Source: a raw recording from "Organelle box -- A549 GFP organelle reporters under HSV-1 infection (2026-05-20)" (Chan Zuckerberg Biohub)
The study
Live A549 human lung adenocarcinoma cells, each well carrying one of eight GFP-tagged organelle markers, are left uninfected or given mCherry-tagged herpes simplex virus 1 (HSV-1) at MOI 3 and filmed on a spinning-disk confocal.

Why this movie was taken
It is one of 15 fields of infected well B3 with the LAMP1 marker; 9 fields of well A3 are the uninfected control. Nobody chose it for what it shows, and it may be uneventful. Four panels show one field: top left, GFP-LAMP1 (lysosome marker), a maximum projection that may not span the cells' whole depth; top right, label-free phase reconstructed from brightfield, one plane; bottom left, viral mCherry, which fills infected cells, one plane; bottom right, Hoechst (DNA), one plane. There are 8 frames, 3 h apart, from 0 to 21 h after virus was added; cells can move, divide or detach unseen between frames. Scale 0.349 µm per pixel. Fluorescence has fixed contrast with gamma 0.7, and the brightest parts can saturate. Bleaching, drift and focus are not corrected. Fields of one well may overlap and are not independent replicates.

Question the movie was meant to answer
Do the LAMP1 signal, cell shape, nuclei and viral mCherry change over 21 h after virus addition, and if so when and in which cells?

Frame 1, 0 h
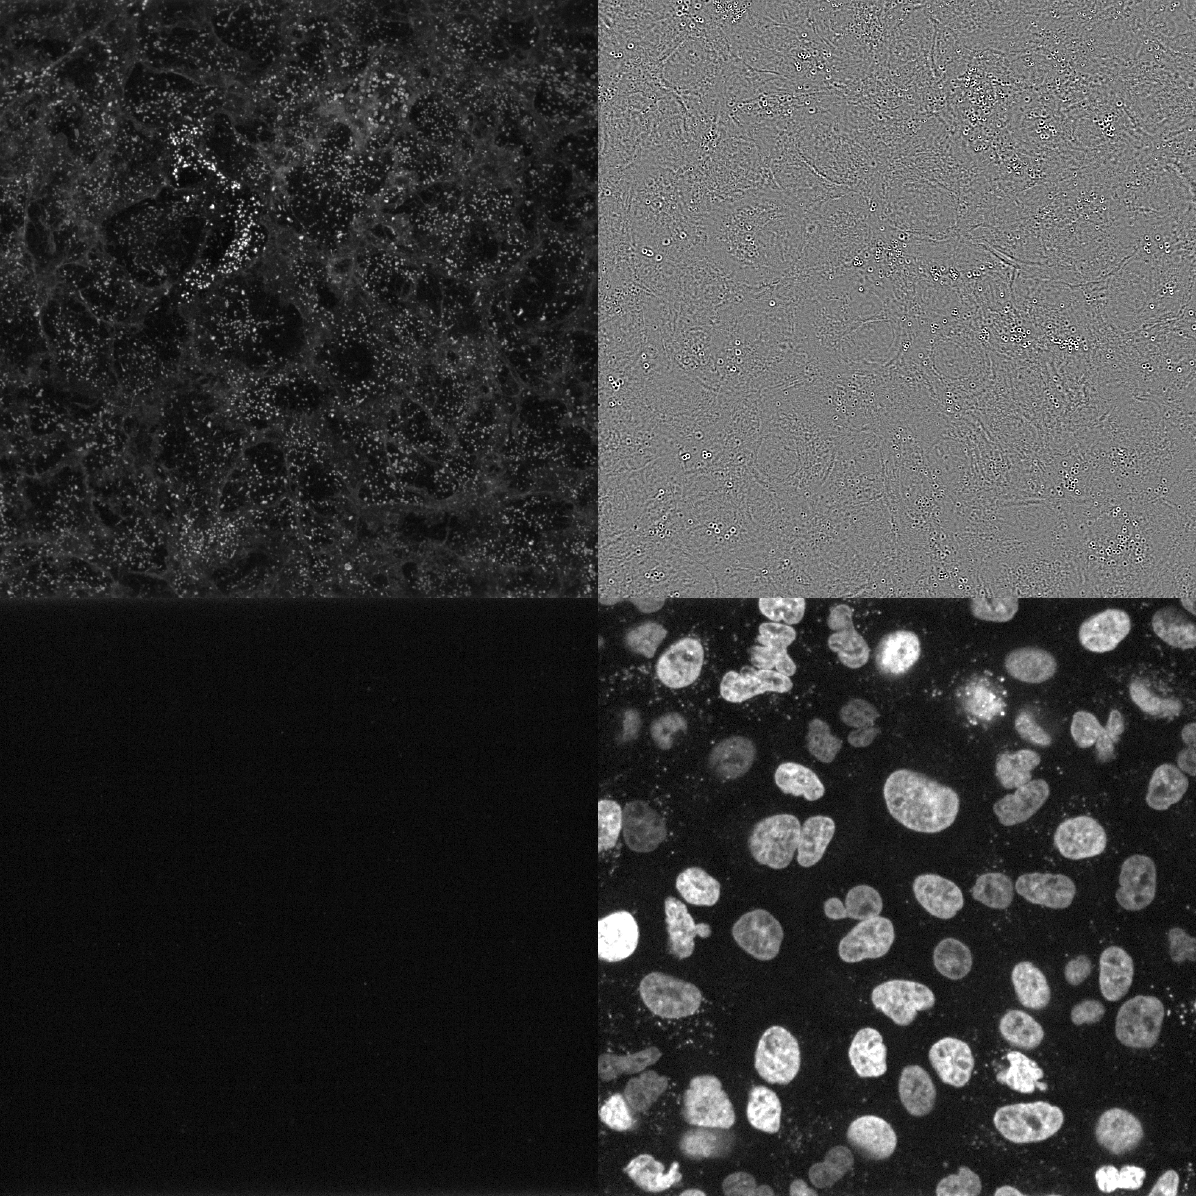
This is a near-confluent sheet of A549 lung epithelial cells, in which LAMP1, a heavily glycosylated membrane protein, marks late endosomes and lysosomes. These compartments receive endocytic and autophagic cargo, degrade it, and travel along microtubules between the cell centre and periphery. HSV-1 enters by membrane fusion, at the surface or from endosomes depending on cell type, and its capsid delivers DNA to the nucleus. There, in other work, replication compartments push host chromatin to the rim (PMC6832731), while later assembly draws on Golgi and endosomal membranes. The movie asks whether lysosomes, nuclei and cell shape change as viral mCherry appears.

At 0 h the cells show no detectable viral expression: the mCherry panel is at background, as expected before the virus has had time to make its proteins. That does not tell us which cells have taken up particles. Lysosomes are small, dispersed puncta around dark nuclear areas, with faint LAMP1 along cell borders, probably a surface pool. Two neighbouring cells carry much brighter LAMP1 puncta, each group beside its own nucleus, against little surface LAMP1; higher reporter expression is the probable reason. Most nuclei are smooth with textured chromatin, but several are lobed or fragmented, and one blurred, speckled nucleus under a granular patch may belong to a dying cell. These irregularities therefore predate visible infection.

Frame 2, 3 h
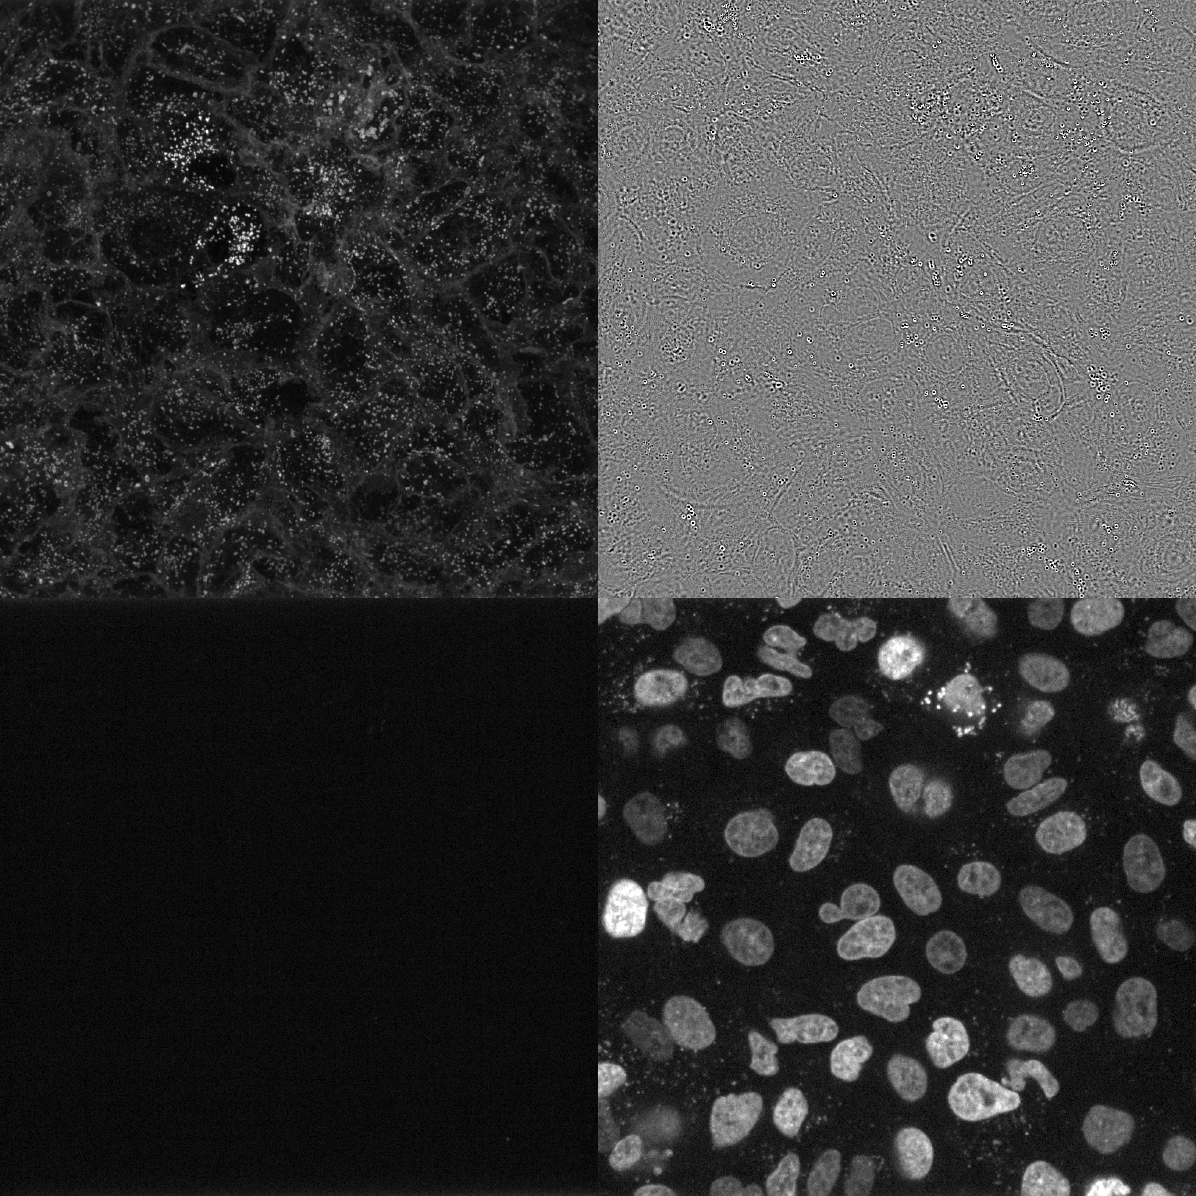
The sheet still shows no detectable viral expression at 3 h: mCherry remains at background, so changes in this interval cannot be assigned to infection. Cells keep moving and possibly dividing. The large indented nucleus near the centre of the upper half has given way to two smaller, adjacent, slightly blurred nuclei. A division between frames is one reading, but the pair holds only about half the in-plane Hoechst that general dimming would predict, so cell movement or a change of depth could also explain it. A coarsely clumped nucleus near the upper right edge could be entering mitosis or breaking up.

Lysosomes remain dispersed puncta in most cells. The two cells with the brightest LAMP1 have moved a little apart, and each keeps its puncta crowded to one side of its own nucleus, where the microtubule centre probably lies.

The speckled nucleus noted as possibly dying now has a sharp outline, ringed by bright Hoechst granules, which weakens that reading. Coarse LAMP1 structures lie in the same area, so its lysosomes may hold engulfed DNA or trapped dye. Overall Hoechst dimming could be bleaching or focus.

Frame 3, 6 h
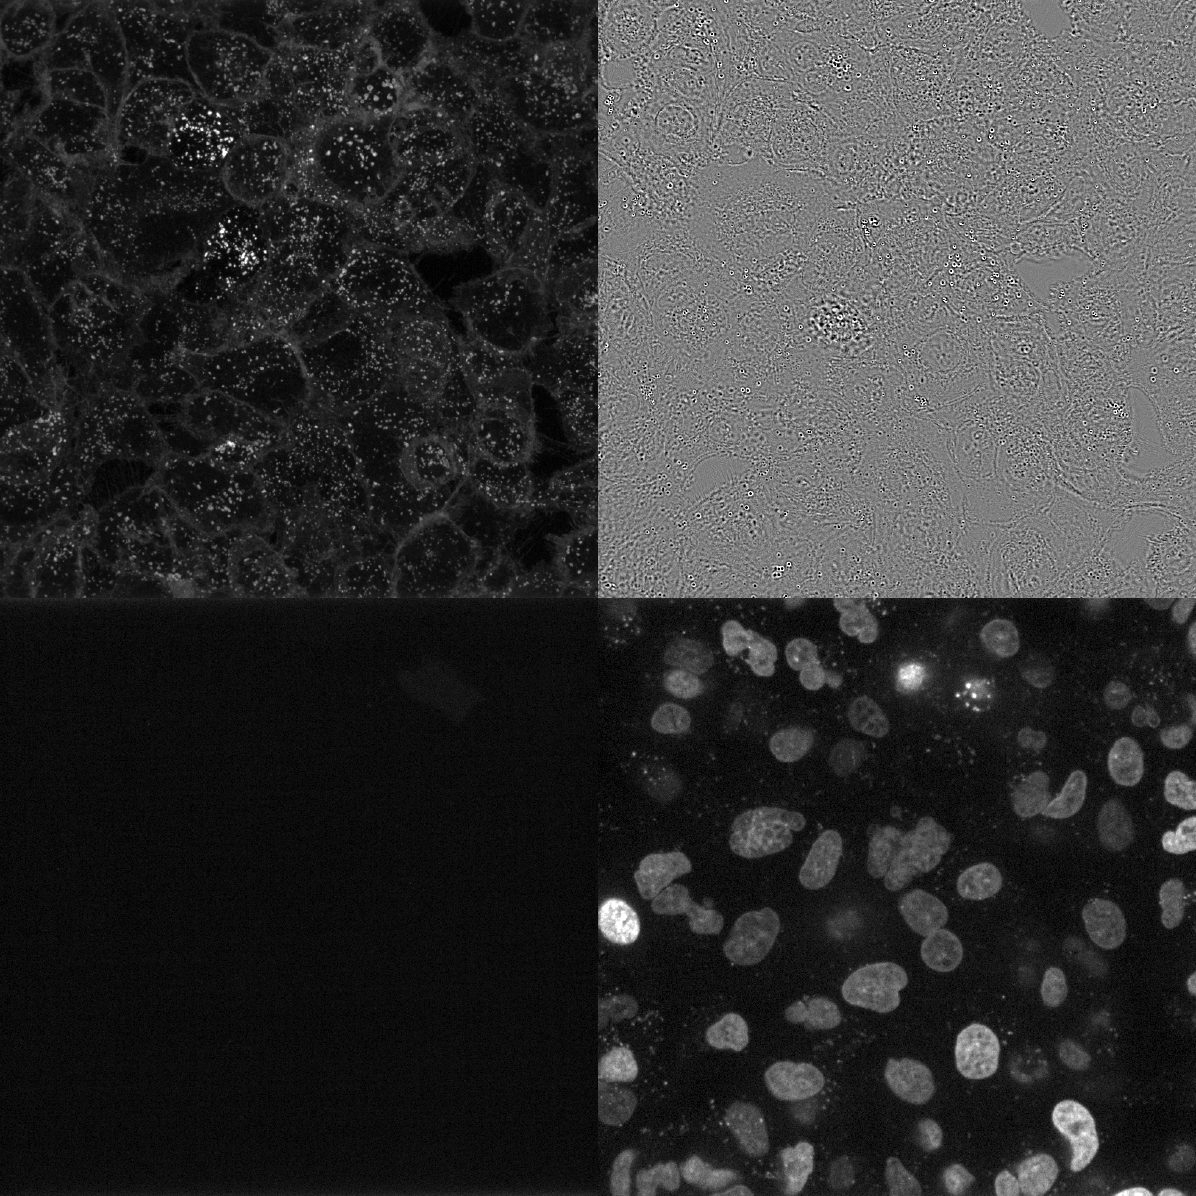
The first cell has begun to show viral expression: one polygonal cell near the upper right carries faint mCherry, while its LAMP1 puncta remain small and dispersed. The rest stay at background, which does not exclude infection, because reporter protein takes time to accumulate.

The sheet is also loosening. Smooth, cell-free gaps have opened, and LAMP1 now outlines many cells as sharp curves, probably because they are contracting and their side membranes are seen edge-on. Early HSV-1 cytopathic effect can do this, but most gaps lie among mCherry-negative cells, so stress or ordinary movement remains possible. One cell left of centre has become coarsely granular over a blurred nucleus, suggesting rounding out of the focal plane, by mitosis or death.

The nucleus ringed by Hoechst granules is now smaller, in a compact cell with coarse LAMP1 puncta, so death is again plausible. Another nucleus has net-like chromatin, without detectable mCherry to tie it to infection.

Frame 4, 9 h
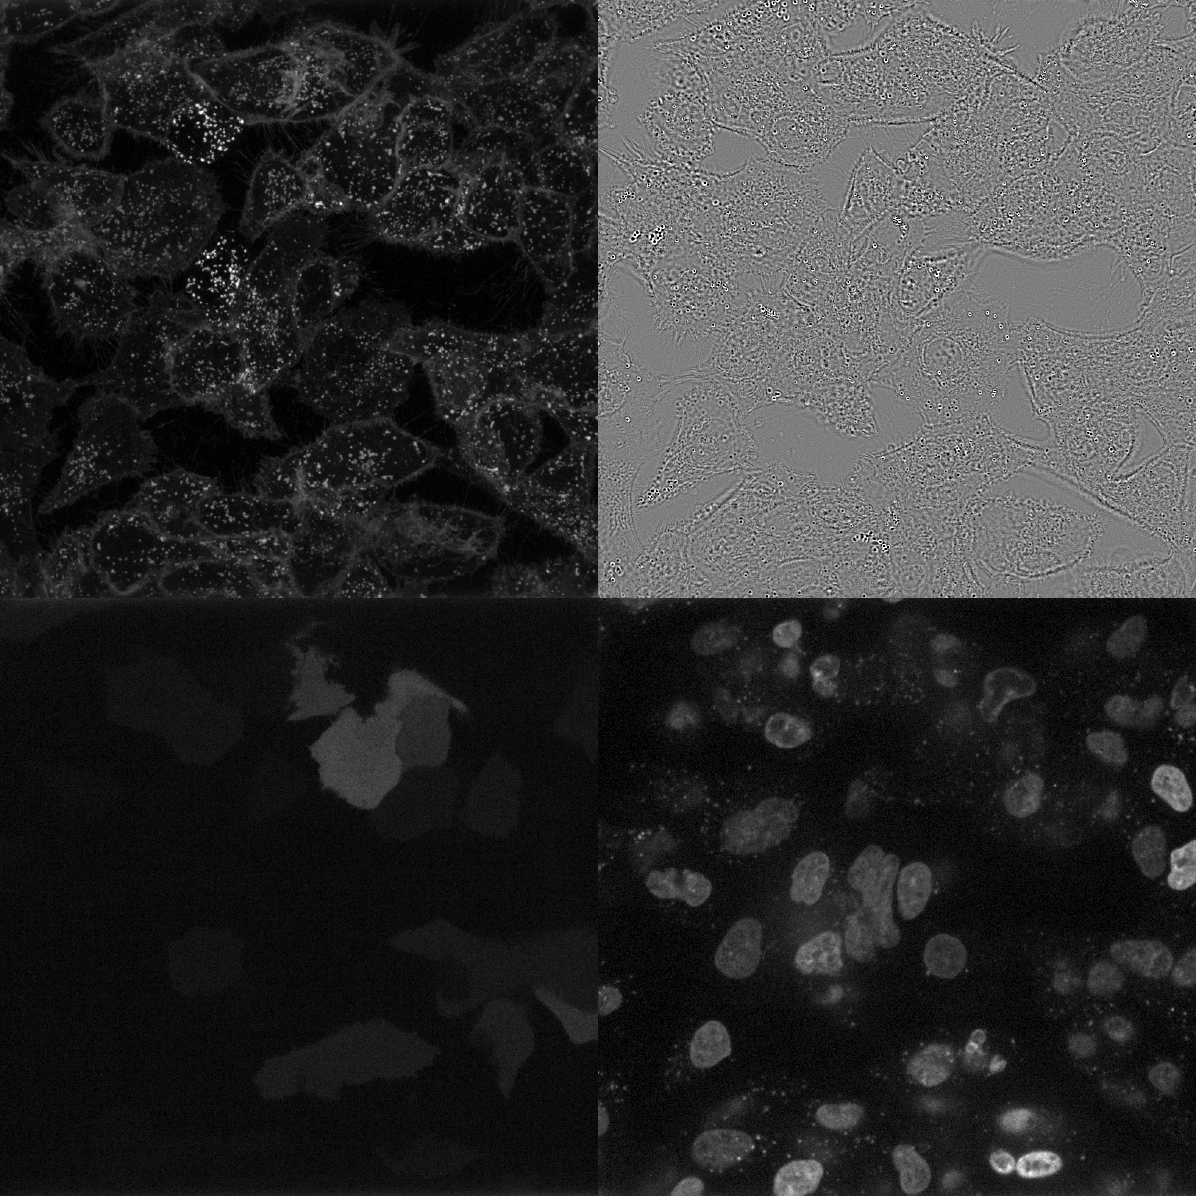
Viral gene expression is now spreading across the sheet, out of step from cell to cell: roughly a dozen cells carry mCherry, from barely detectable to bright. The brightest cluster lies near the single positive cell of 6 h, which is probably among them. Different entry times or genome doses could explain the range, and mCherry-negative cells may still be infected.

One nucleus within this bright cluster now has a dark interior with Hoechst confined to its rim, as expected if viral replication compartments are pushing host chromatin outward. The nucleus of the upper cell with very bright LAMP1, even at 6 h, has become patchy with a sharper rim just as its mCherry first rises. The net-like nucleus of 6 h has become more even while its cell stays mCherry-negative, so its texture cannot yet be tied to infection.

Cells have pulled apart much further, so gaps now take up about a sixth of the field and are crossed by fine LAMP1-marked retraction fibres. Positive and negative cells both border them, so hidden infection, or stress on the sheet, must be involved as well as visible expression. Lysosomes remain mostly small, scattered puncta in positive cells, with no clear virus-linked change. The granular rounded cell is no longer evident, its fate unseen.

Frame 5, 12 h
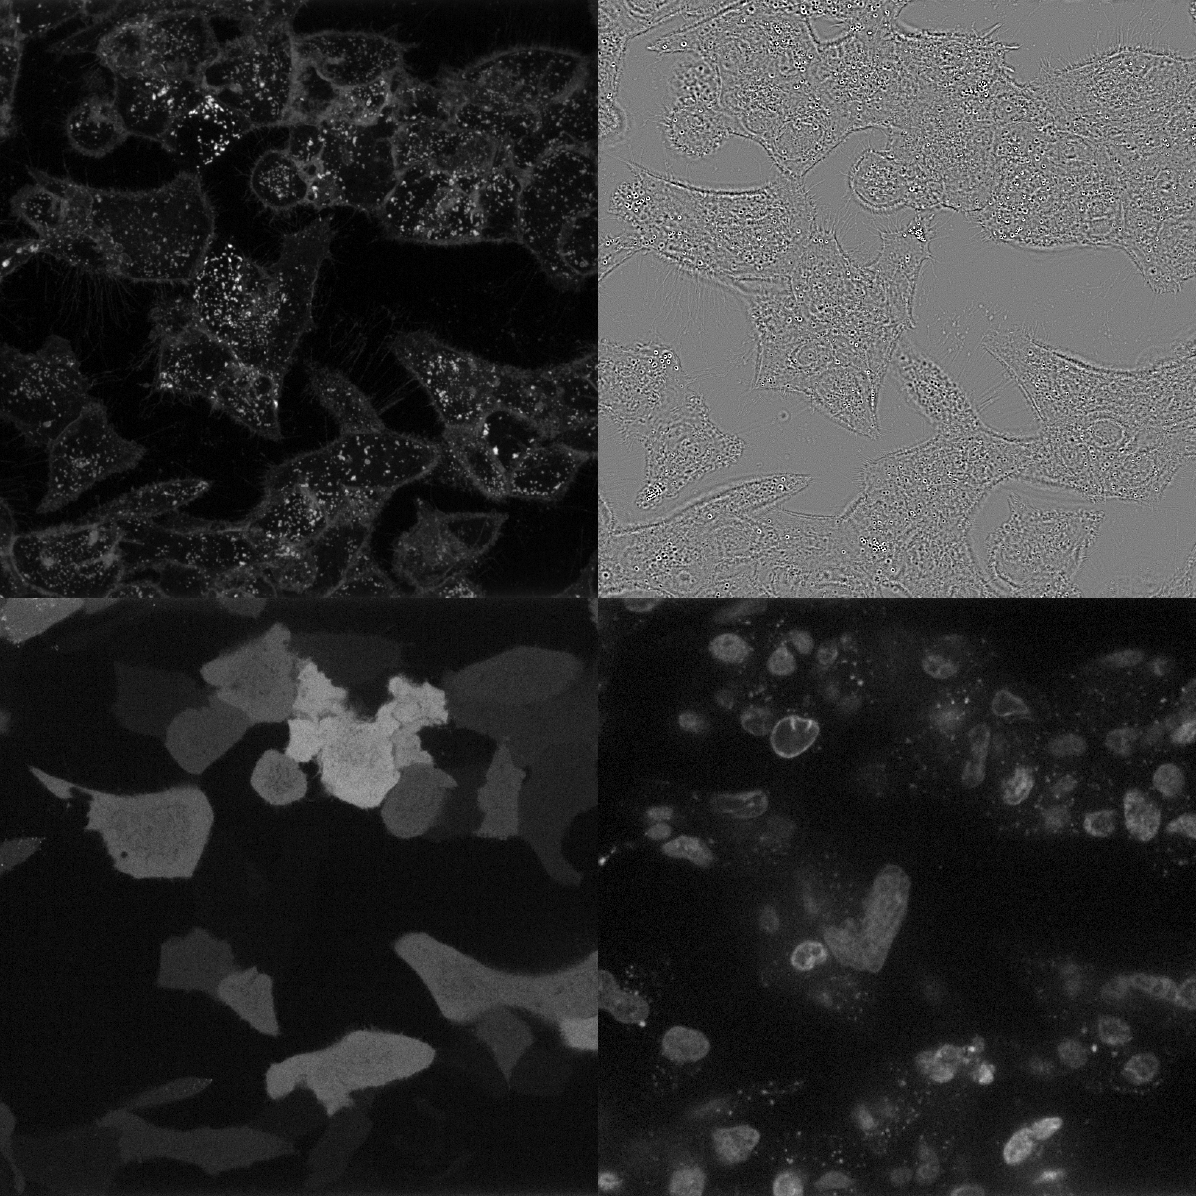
Infection has moved into strong viral gene expression: mCherry now fills over twenty cells, and many already positive have brightened severalfold. The broad cell left of centre went from background to clearly positive in three hours, so infected cells are still out of step.

Nuclear remodelling is following. The best-tracked case is the nucleus under the bright LAMP1 puncta in the upper cell: even at 6 h and patchy at 9 h, it is now hollow with Hoechst at its rim, while its mCherry has risen about sevenfold. A hollow nucleus also lies in the broad left cell, but a second, blurred nuclear signal sits beside it and a weakly positive cell adjoined it at 9 h, so its origin is less sure. Together these strengthen the reading that replication compartments are displacing chromatin. The first hollow nucleus has become smaller.

A formerly angular cell rounded up as its mCherry rose, and the brightest cluster has become ragged, consistent with viral disruption of the cytoskeleton and adhesion. The central group has also pulled away. It is barely above mCherry background from the lower LAMP1-bright cell across to the large V-shaped nucleus, and the brightest puncta still keep to one side of that area.

Lysosomes look coarser or more clustered in some positive cells, but most remain dispersed, and thicker, contracted cells would crowd puncta in projection.

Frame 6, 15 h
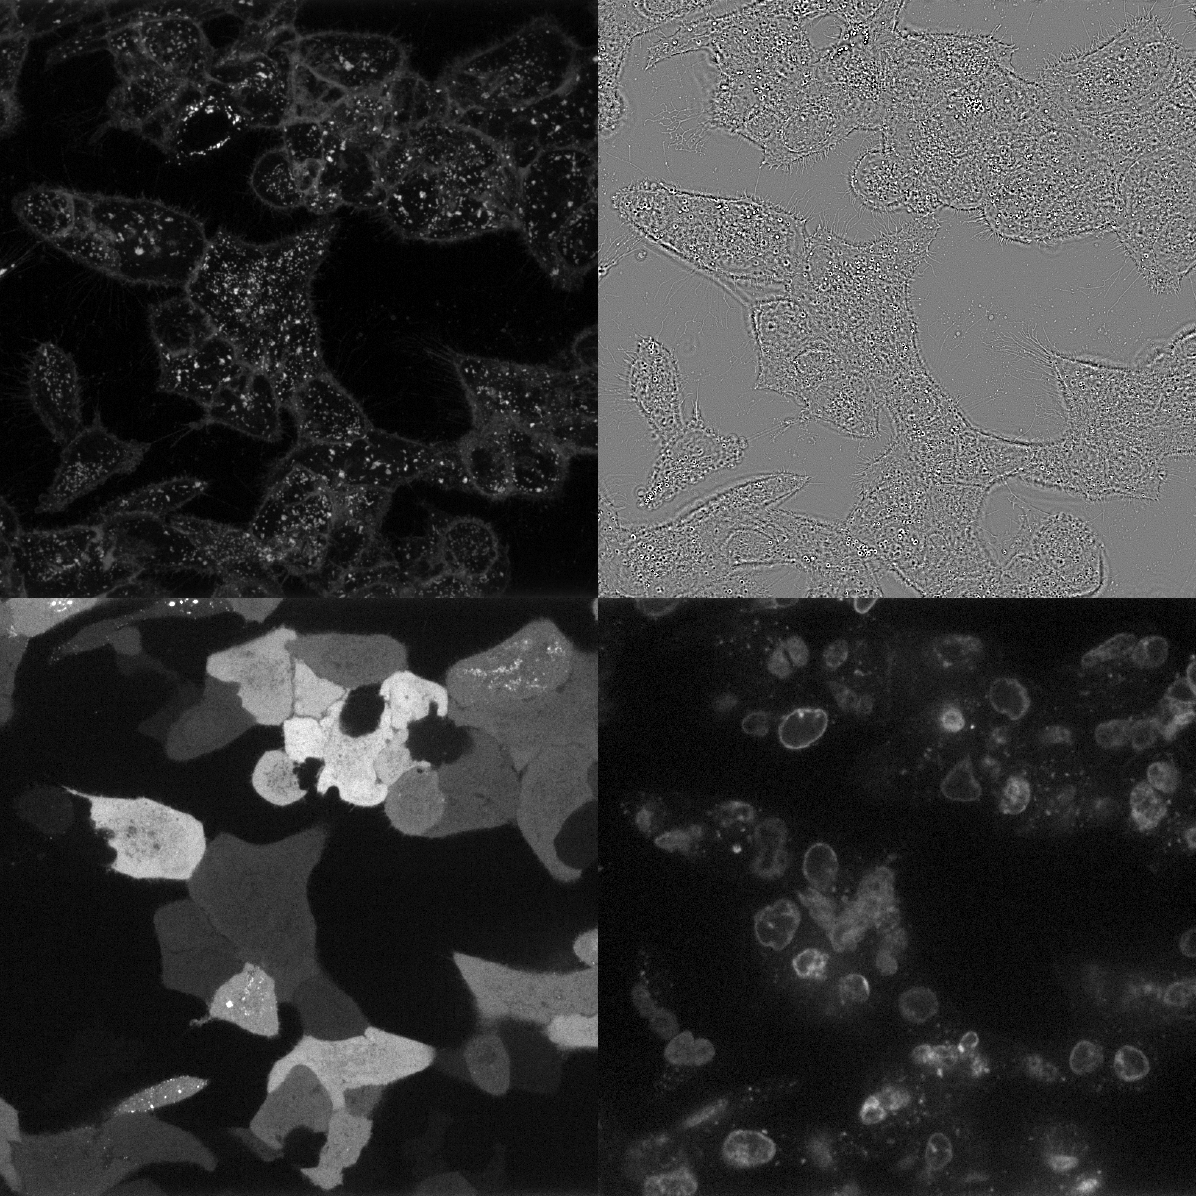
Viral expression has reached most of the sheet by 15 h, and infected cells in the central group have probably fused. At 12 h the brightest LAMP1 puncta lay only in the part of the group belonging to the lower LAMP1-bright cell; now they are spread almost equally through the whole broad central cell, over the V-shaped nucleus and into its far arm. One even level of weak mCherry fills this area with no internal border, and it holds a hollow, rimmed nucleus beside the ragged V-shaped one. Mixing of lysosomes and cytoplasm around several nuclei is what a syncytium would show. Viral glycoproteins can fuse membranes, but in other work wild-type HSV-1 rarely fuses cells, whereas syncytial variants do (PMC5962101). One cell spreading over another is the alternative.

In the upper-right group, a bright strip-like cell and its dimmer neighbour have been replaced by one evenly filled area, possibly another fusion. Sharp steps in mCherry elsewhere show that many touching cells remain separate. More nuclei are hollow with rim Hoechst.

Bright mCherry puncta have appeared in a few cells, including the triangular cell below the central one. They could be viral protein gathering at assembly sites, or mCherry taken into lysosomes; no clear LAMP1 match settles this.

Lysosomes are now changing in some infected cells: the brightest LAMP1 puncta ring the upper hollow nucleus, and the broad left cell has fewer, larger ones. Dark patches in that cell's mCherry could be swollen vesicles.

